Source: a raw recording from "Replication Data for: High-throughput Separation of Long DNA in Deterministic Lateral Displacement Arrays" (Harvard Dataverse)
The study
The authors pump stained, purified DNA through PDMS micropillar arrays (deterministic lateral displacement, in which large particles are meant to be shifted sideways and small ones to follow the flow) and vary DNA length, concentration and flow speed. There are no cells; transport is passive.

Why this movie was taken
It is one of a series at different pressures and lambda concentrations, imaged at the array inlet or outlet to measure the sideways distribution of DNA. Here phage lambda DNA (48.5 kbp, 3.7 µg/mL, dilute) is mixed with a 0.25-10 kbp ladder (100 µg/mL) at 3000 mbar, about 27 mm/s in the gaps; outlet region. Sample enters along one side, beside DNA-free buffer. Two panels show the same region simultaneously: left lambda (YOYO-1), right ladder (YOYO-3); sides and dyes are inferred, panels are not registered and bleed-through is uncorrected. Flow is right to left (inferred). Pillars are unstained, pitch about 18 µm. Widefield, 10x, 1.6 µm/pixel; 220 frames, 51.7 ms apart, 4.29-15.63 s of a 20 s recording. Exposure is 50 ms, so DNA can cross a whole panel within one frame and is motion-blurred. Contrast is fixed separately per panel, so brightness cannot be compared between them.

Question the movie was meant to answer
At this pressure and concentration, where across the array width do the long and short DNA leave, and do their positions differ?

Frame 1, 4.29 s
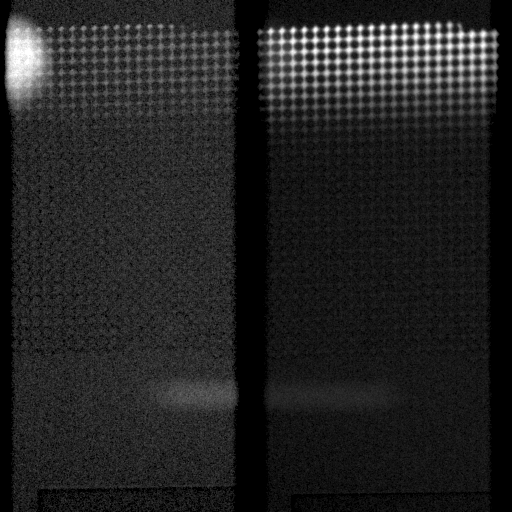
The system is a purified mix of two DNA populations carried passively by pressure-driven flow: a few long lambda coils (48.5 kbp) among an excess of short ladder fragments (0.25-10 kbp), all outlined as they thread between unstained pillars. In deterministic lateral displacement, a coil too large for the flow lane beside a pillar is bumped sideways at each row, while smaller molecules zigzag back and follow the flow. DNA is soft, however. At about 27 mm/s in the gaps, shear probably stretches coils faster than they can relax, so their effective size is uncertain. The experiment asks whether lambda still leaves displaced from the ladder.

At present the ladder fills the gaps of roughly the first nine rows along one side, presumably the sample-entry side, falling to half strength near the sixth row and fading gradually into the DNA-free buffer. Lambda forms a fainter lattice that starts at the same wall but keeps its strength farther, falling to half about one and a half rows (roughly 25 µm) deeper. Ladder bleed-through alone would copy the ladder's profile, so at least part of this lattice is probably real lambda, slightly displaced. No separate lambda band stands out deeper in the array. One intense glow at the downstream end covers pillars as well as gaps, spreads beyond the outermost row and has a weak ladder-panel counterpart, which suggests out-of-focus or stray light; later frames should discriminate.

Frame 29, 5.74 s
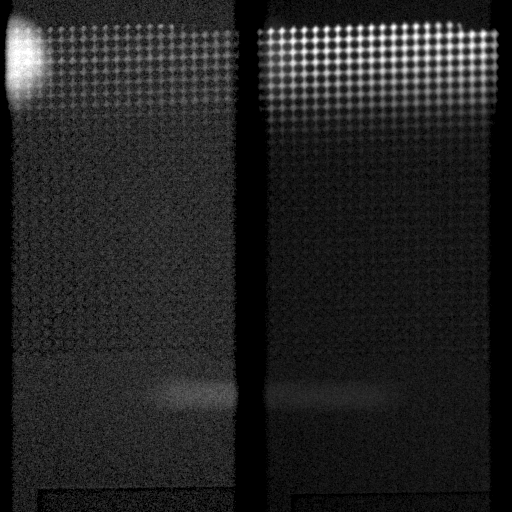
The bulk transport remains in steady state: pressure keeps replacing the DNA, yet its sideways distribution holds. Over 1.45 s the ladder keeps the same sample-side rows and gradual edge, and lambda still extends slightly deeper than the ladder without forming a separate band.

Extra DNA does arrive along single lanes. At 5.38-5.43 s lambda brightens along the ninth row, at the inner margin, and the ladder rises in the same row and stays raised there until about 5.6 s, so a patch of mixed DNA is probably passing. At 5.58 s a faint, short lambda streak also appears for one exposure about 11 rows beyond the margin, in otherwise DNA-free buffer and with no visible ladder counterpart. It could be a small, strongly displaced clump, but it covers less than half the view and is weak, so its identity is uncertain.

The intense downstream glow does not move. Unbound DNA would cross this region in tens of milliseconds, so the glow is not a passing clump. Because it veils pillars and gaps alike and reaches beyond the outermost row, stray or out-of-focus light is likelier than lambda held between pillars, though immobilised DNA out of focus is not excluded.

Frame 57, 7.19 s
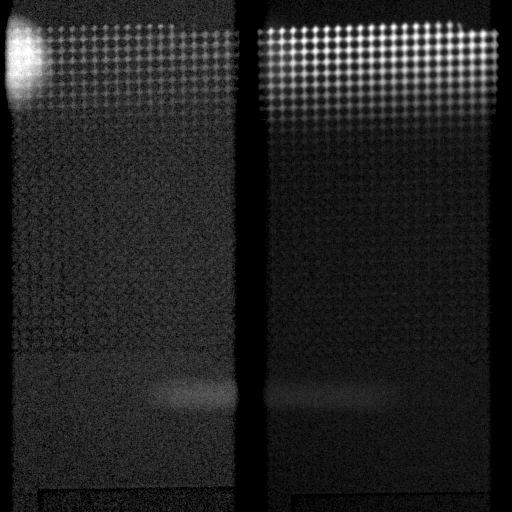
The system is still in steady state: pressure-driven flow replaces the DNA many times over, but neither population moves to a lasting new exit position. The inner margin does breathe a little. Around 6.3-6.6 s the outermost ladder rows, about the tenth to twelfth, brighten for a few tenths of a second, and by about 6.85-7.2 s they have fallen back by roughly a fifth, below their level at 5.74 s. The lambda margin moves with them. A small sideways wobble of the sample-buffer interface would carry both populations together in this way.

Lambda still stays bright about one and a half rows deeper than the ladder, and no lambda band appears farther into the buffer. Stretched coils probably escape most of the displacement expected of a compact object of their size, although ladder bleed-through may add to the lambda lattice near the sample wall. The downstream glow remains fixed, again arguing against freely flowing DNA.

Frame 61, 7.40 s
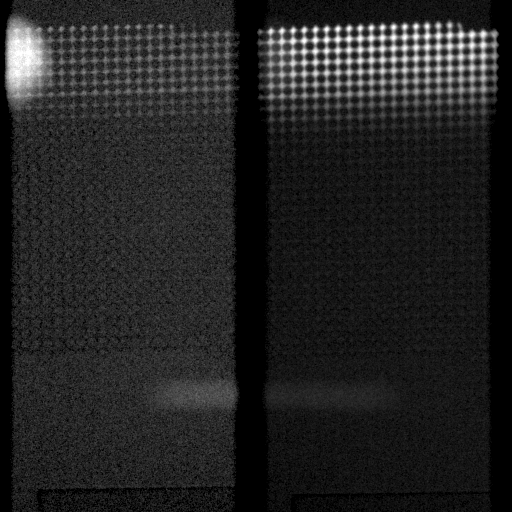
Extra long DNA is probably carried along one lane in a short burst. In the exposure at 7.40 s lambda brightens along about the seventh row, continuously across the panel, and this line was absent 52 ms earlier. The ladder brightens in the same row. Beside the sample wall the lambda lattice is only about a quarter of the ladder's on this display, which caps ladder bleed-through, and the lambda rise here exceeds that cap several-fold. A patch or clump holding both DNAs therefore fits better than bleed-through.

A single lambda molecule would not show: 3.7 µg/mL is about 0.07 molecules per µm³, so thousands should pass each gap per exposure. The line must come from many molecules together.

The DNA keeps to one lane for about 20 pillars, but with a row shift of 1/50 even a zigzagging molecule changes lane only about once in 50 pillars, so this does not show bumping. The line lies inside the ladder-filled rows. The margin itself is little changed since 7.19 s, with lambda still slightly deeper than the ladder.

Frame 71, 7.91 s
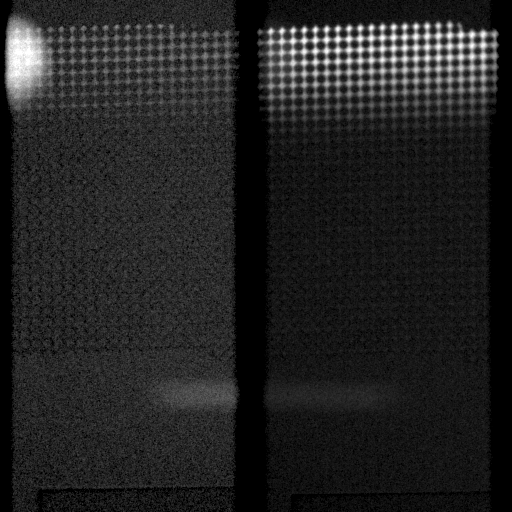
DNA-rich patches or clumps are probably passing along the inner part of the sample stream. The lambda line seen at 7.40 s is gone by 7.50 s. A line appears one row farther in at 7.71 s, then in the original row at 7.76 and 7.81 s, and by 7.91 s only a trace barely above flicker remains, again one row farther. Because DNA crosses this region within an exposure and the order of lanes is not progressive, these are probably separate arrivals, not one object migrating sideways.

The ladder brightens in the same rows at 7.71-7.81 s by a comparable amount. The lambda rise is several times larger than ladder bleed-through could supply, so the passing material probably holds both populations: either many-molecule aggregates or streaks of unevenly mixed sample fluid.

The bulk populations do not move. Lambda still fades slightly deeper than the ladder, with no separate displaced band.

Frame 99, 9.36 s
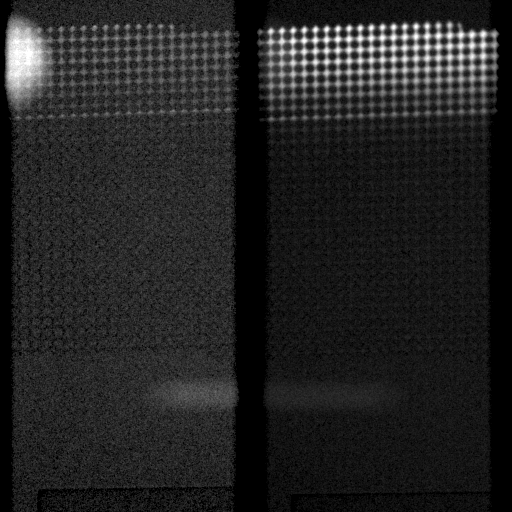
A strongly displaced object leaves the array, and a train of mixed DNA follows along the sample margin. At 9.21 s one lambda streak crosses the whole view about 18 rows beyond the sample margin and roughly three rows from the far side, absent in the exposures before and after. If it entered with the sample, it must have been bumped row after row upstream; stained debris in the buffer is also possible. Its ladder-panel trace is only about 8% as strong, so it may be lambda alone with slight bleed-through.

From 9.26 s a sharp line runs along the ninth row, at the inner edge of the sample stream, and is strongest at 9.36 s. Having lasted at least three exposures, each longer than the crossing time, it cannot be one compact object; a long strand, a string of clumps or a streak of DNA-rich fluid is likelier. Here the ladder rises about as much as lambda, far more than bleed-through from lambda would give judging by the displaced streak, so this material probably contains both DNAs. Its regular beading probably reflects DNA slowing in the open spaces and speeding through the narrow gaps.

The bulk populations keep their positions, lambda slightly deeper than ladder.

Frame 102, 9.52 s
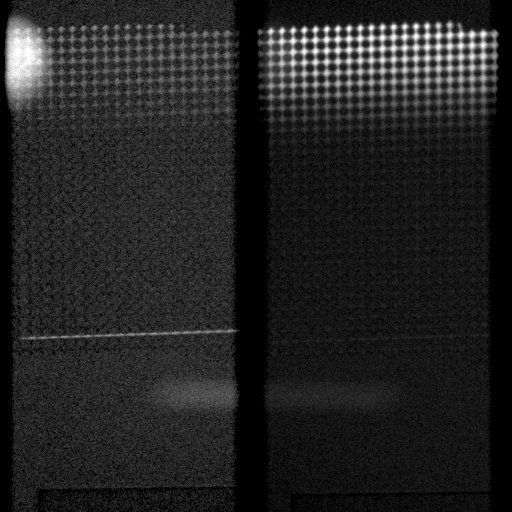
At 9.52 s another discrete, strongly stained object, probably a lambda-rich aggregate, leaves almost at the far side of the array. It draws one continuous streak about 20 rows beyond the sample margin and roughly one row from the last pillars, where none was visible 52 ms earlier. It is about five times brighter than the streak at 9.21 s and two rows farther out, so at least two such objects have passed within about 0.3 s. If they entered with the sample, they must have been bumped upstream row after row. The streak follows the row tilt, as a bumped object would, but a view of 20 pillars is too short to exclude a zigzag once per 50. Stained debris carried in by the buffer remains possible.

The ladder-panel counterpart is only about 7% as strong, nearly the same fraction as at 9.21 s, which is what bleed-through of one dye would give. The object therefore probably carries the lambda dye and little or no ladder.

The bulk lambda and ladder have not moved, so this shows rare, large displacement of a big object rather than of ordinary coils. The mixed line at the sample margin weakened at 9.42 s and vanished by 9.47 s, after about 0.2 s.

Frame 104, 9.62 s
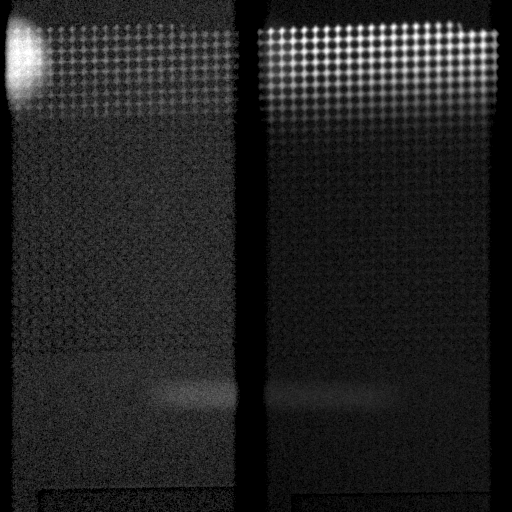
The strongly displaced object has left the outlet and nothing follows it immediately, so these passages are brief and sporadic rather than a steady displaced lambda stream. Its streak near the far side of the array is absent at 9.57 s and still absent at 9.62 s. The 27 mm/s figure applies in the narrow gaps; DNA slows in the wider spaces between them, so crossing this view probably takes roughly 20-40 ms, still within one exposure. A single compact aggregate would therefore be expected to appear in one exposure and then clear. The clean disappearance also argues against DNA snagged on the pillars in view.

At 9.57 s a fainter lambda line returns along the ninth row, at the inner margin of the sample stream, and by 9.62 s it has faded back into the lattice. The ladder rises in that row too, but less than lambda, so the passing material is probably a small lambda-enriched patch of mixed DNA.

The bulk populations hold their places: lambda fades only slightly deeper than the ladder, and no displaced lambda band fills the rows between.

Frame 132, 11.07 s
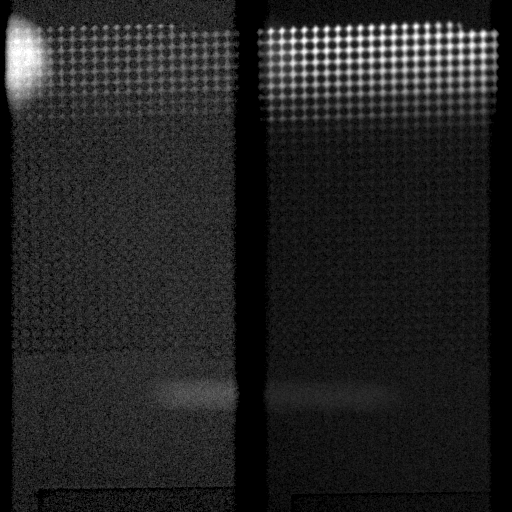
The outlet stays in steady state, with changes only where the sample stream meets buffer. Both bulk populations still leave beside the sample wall, and no further streak appears near the far side after 9.52 s.

The main change is a temporary retreat of the sample edge. From about 10.4 to 11.1 s the outermost ladder rows, roughly the tenth to twelfth, dim together and the weak outer lambda dims with them. This lasts over half a second, far longer than DNA takes to cross the view, so it probably reflects the sample-buffer interface shifting slightly toward the sample wall.

Brief lane-by-lane arrivals continue on top of this. Lambda brightens in about the eighth row at 10.03-10.09 s and fades by 10.14 s. At 11.07 s a thin line runs along the ninth row in both panels. The ladder rises there at least as much as lambda, whereas the far-side streaks left under a tenth of their signal in the ladder panel, so this line probably contains both DNAs and is not lambda bleed-through. Bulk lambda still extends only slightly deeper than ladder.

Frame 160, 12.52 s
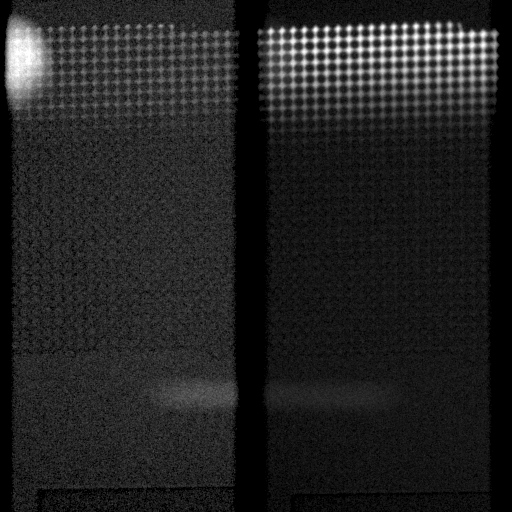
The bulk DNA remains in steady state while discrete lines pass both inside the sample stream and at its edge. At 11.38 s a strong line runs along about the sixth row in both panels, so mixed DNA is probably passing. At 11.54 s a lambda line of similar strength appears one row nearer the sample wall, and here the ladder barely rises, so this one is lambda-rich. It fades at 11.59 s, and lambda brightens in the same row again at 11.80 s. DNA crosses this view within one exposure, so these are separate arrivals or parts of a long strand.

Lines inside the stream are hard to explain by bumping. Continuous bumping along the array should have carried an object out of the sample stream by the outlet, as may have happened to those that left near the far side. This material may deform and zigzag, be unevenly mixed fluid, or have broken loose from pillars only a short way upstream.

The margin also swings outward: from about 11.6 to 12.4 s the tenth and eleventh rows fill in both panels, with a distinct line in the eleventh row at 12.31 s. By 12.52 s those outer rows have dimmed again, lambda is relatively strong in the eighth row, and no separate displaced lambda band appears.

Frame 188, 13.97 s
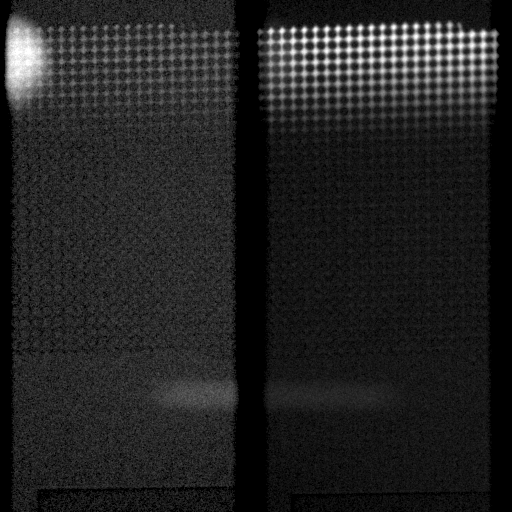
The outlet remains in steady state, and the only activity is uneven filling of single sample lanes. The strong eighth lambda row of 12.52 s has weakened by 12.78 s. A line crosses about the sixth row in both panels at 13.04 s, and the eighth row is prominent again at 13.45-13.50 s, when the ladder rises there by a similar amount. By 13.97 s the rows are even again.

Each line lasts only one or two exposures. That is much briefer than the slow swings of the outermost rows, so a wobbling sample-buffer interface is not the best explanation for the lines themselves. Clumps, or patches of unevenly mixed sample fluid, perhaps shed from DNA snagged upstream, would pass this quickly. During a transit of a few tens of milliseconds, kilobase-scale DNA should diffuse only about 1 µm against an 18 µm pitch, so any extra DNA would stay in its lane as a sharp line. These weak lines therefore need not be aggregates, unlike the bright streak at 9.52 s.

No far-side streak appears, and lambda keeps its small lead over the ladder without forming a separate band.

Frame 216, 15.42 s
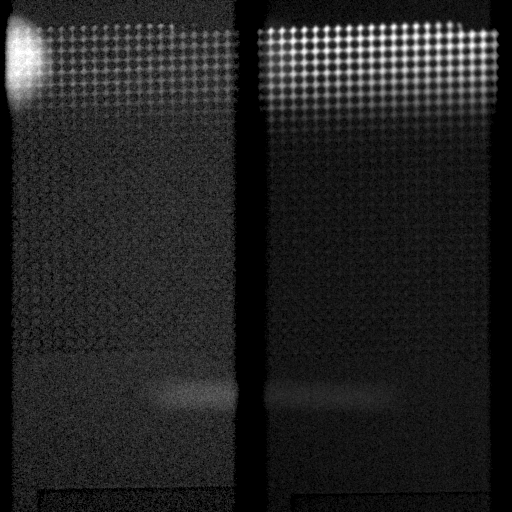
Lambda-rich material continues to reach the outlet lane by lane, now including the strongest line within the sample rows, while the bulk exit position holds. At 14.07-14.12 s a line brightens about the sixth row. At 14.23 s lambda brightens there and in about the eighth row at once, and at 14.28 s the eighth-row line peaks at roughly twice its previous strength before sinking back by 14.33-14.44 s. The ladder rises in the same row less than half as much, so this material is enriched in lambda but probably not free of ladder. A sideways wobble of one sample-buffer interface would not explain a lone inside line, so DNA patchiness from upstream, such as clumps or strands shed from snagged material, probably contributes.

The margin itself also swings. Around 14.65-14.75 s the tenth and eleventh rows fill in both panels, and by 14.95 s they have emptied while lambda brightens sharply in the eighth row. By 15.42 s that row has dimmed, but the margin stays retracted. Unsteady feeding of the sample stream could cause this. Elastic DNA waves are a weaker explanation, since arrays showing them were run at 400 µg/mL lambda, about four times the overlap concentration [PMC10893274], whereas lambda here is about a hundred-fold more dilute.

Lambda still fades only about one and a half rows deeper than ladder.

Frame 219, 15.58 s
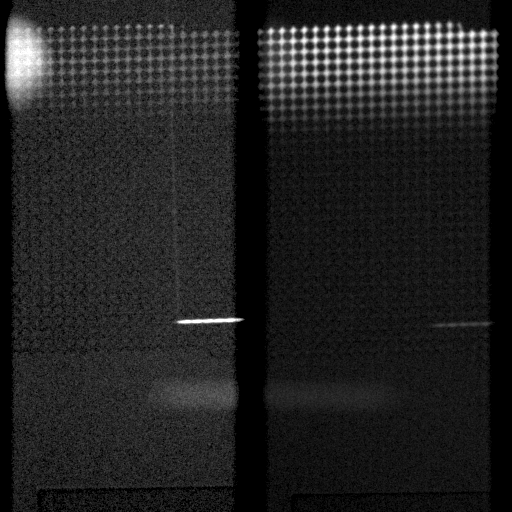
Another strongly displaced object, again probably a lambda-rich aggregate, enters the outlet near the far side of the array. Its streak lies about 19 rows beyond the sample margin and roughly two rows short of the last pillars, between the exit rows of the two at 9.21 and 9.52 s, so such passages are sporadic but end in nearly the same place. It is several times brighter than either. If the object entered with the sample, repeated bumping upstream is the likeliest cause; debris carried by the buffer remains possible.

The object was caught part-way: its streak covers only about six upstream pillar spacings and then stops. The 15.53 s frame shows no earlier part downstream, which supports the inferred flow direction and suggests the exposure ended while the object was still travelling. The faint line running straight across the lanes from the end of the streak is probably camera readout smear, not DNA.

The weak ladder-panel counterpart is again only about a tenth of the lambda signal, as expected for bleed-through of one dye. Bulk lambda and ladder still leave side by side near the sample wall, with lambda slightly deeper, so only rare large objects are strongly displaced.

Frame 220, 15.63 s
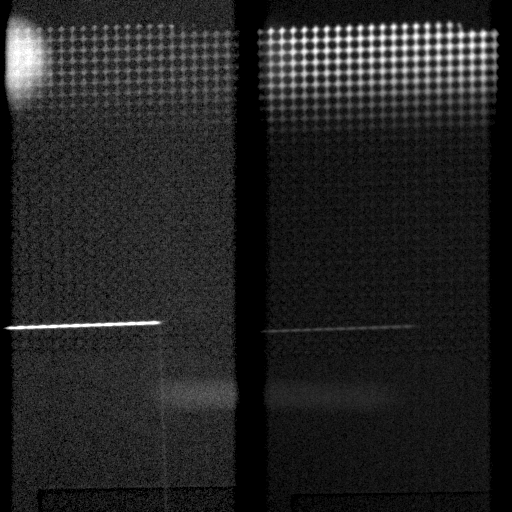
The aggregate seen entering at 15.58 s completes its passage out of the array. Its streak resumes slightly downstream of where it stopped and runs to the downstream edge, so one object was divided between two exposures. This strongly supports the inferred flow direction. The gap of roughly 1.7 pillar spacings, or 30 µm, in about 1.7 ms between exposures suggests a mean speed near 18 mm/s, plausible because fluid slows between the gaps. At that speed it crosses this view in about 20 ms, within one exposure.

The object stays in one lane across both frames, following the row tilt away from the sample side. Bumping predicts this, but so does the long stretch between zigzags in an array with a 1/50 row shift, so its exit so far from the sample is the stronger sign of displacement. Its origin in the sample remains inferred. Its weak ladder counterpart, near a tenth of the lambda signal, is probably bleed-through.

Bulk lambda and ladder still exit beside the sample wall, with lambda reaching about one and a half rows deeper. This movie thus shows sporadic strong displacement of large objects, probably aggregates, and at most a slight, strongly overlapping shift of ordinary long DNA relative to short.

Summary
Pressure drives stained DNA passively between pillars, where objects too large for the flow lane beside each pillar are bumped sideways and smaller ones follow the flow. From 4.29 to 15.63 s the outlet stayed near steady state: the ladder filled roughly the first nine rows beside the sample wall and faded into buffer, and the fainter lambda lattice occupied the same rows but faded about one and a half rows deeper.

Extra DNA arrived in single lanes for one to a few exposures, at the inner margin (5.38, 7.71, 9.26-9.42, 14.28 s, the strongest) and inside the stream (11.38, 11.54, 14.07 s). Many lines held both DNAs, suggesting clumps or patchy sample. Separately, the outermost rows of both populations filled and emptied over some tenths of a second (full near 6.4, 12.0 and 14.7 s, low near 10.7 s), as a wobbling sample-buffer interface would do.

Three times, at 9.21, 9.52 and 15.58-15.63 s, a bright object, probably a lambda-rich aggregate, left 18-20 rows beyond the margin. The last was split between two exposures, supporting right-to-left flow at about 18 mm/s. The fixed downstream glow is most likely stray or out-of-focus light.

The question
The movie answers partly. Ladder DNA leaves beside the sample wall, in about the first nine of some 30 rows, throughout (for example 4.29, 7.40, 9.62, 13.97, 15.63 s), falling to half strength near row 6. Lambda leaves over largely the same rows but falls to half near row 8, a lead of 1.2-1.7 rows (roughly 20-30 µm) that holds throughout. Because ladder bleed-through would only pull the two profiles together, this small lead is probably real, and true lambda may lie deeper still. It is not a usable separation: the populations overlap almost completely and no separate lambda band appears. In another recording of the same mixture at 1000 mbar the lead is about four rows, so faster flow probably reduces displacement, as expected if coils are stretched or deformed. Only rare objects exit near the far side, and they probably do not represent ordinary coils. Single-dye controls and inlet images would be needed.

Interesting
1. Strong displacement ends in nearly the same place: three objects differing more than 20-fold in streak signal left within about three rows of each other, with only one faint, partial streak at an intermediate row (5.58 s). Aggregates above a critical size may bump continuously. Each left only about 7-10% of its lambda signal in the ladder panel, as one dye with bleed-through would, so these objects hold little ladder. Confidence is moderate for bumping, low for DNA identity. Test with inlet-outlet tracking, DNA-free buffer runs, DNase treatment and dye swaps.

2. The last object stayed compact: its streak begins and ends abruptly, suggesting a body shorter than about one pillar spacing rather than a long trailing strand. It may be tightly entangled or condensed DNA that resists shear, or stained debris. Confidence is low to moderate. Test with sub-millisecond, high-magnification imaging across pressures.

3. Lane-by-lane bursts differ in content: the train at 9.26-9.42 s carried both DNAs, while the line at 11.54 s was nearly pure lambda. The bursts fall across rows three to nine and lose correlation within about 0.1 s, faster than the margin swings, so they probably arise from patchy sample or DNA shed upstream rather than from interface wobble. Confidence is low to moderate. Test by imaging upstream pillars and the inlet, and checking whether lines persist after switching to buffer or in a fresh device.

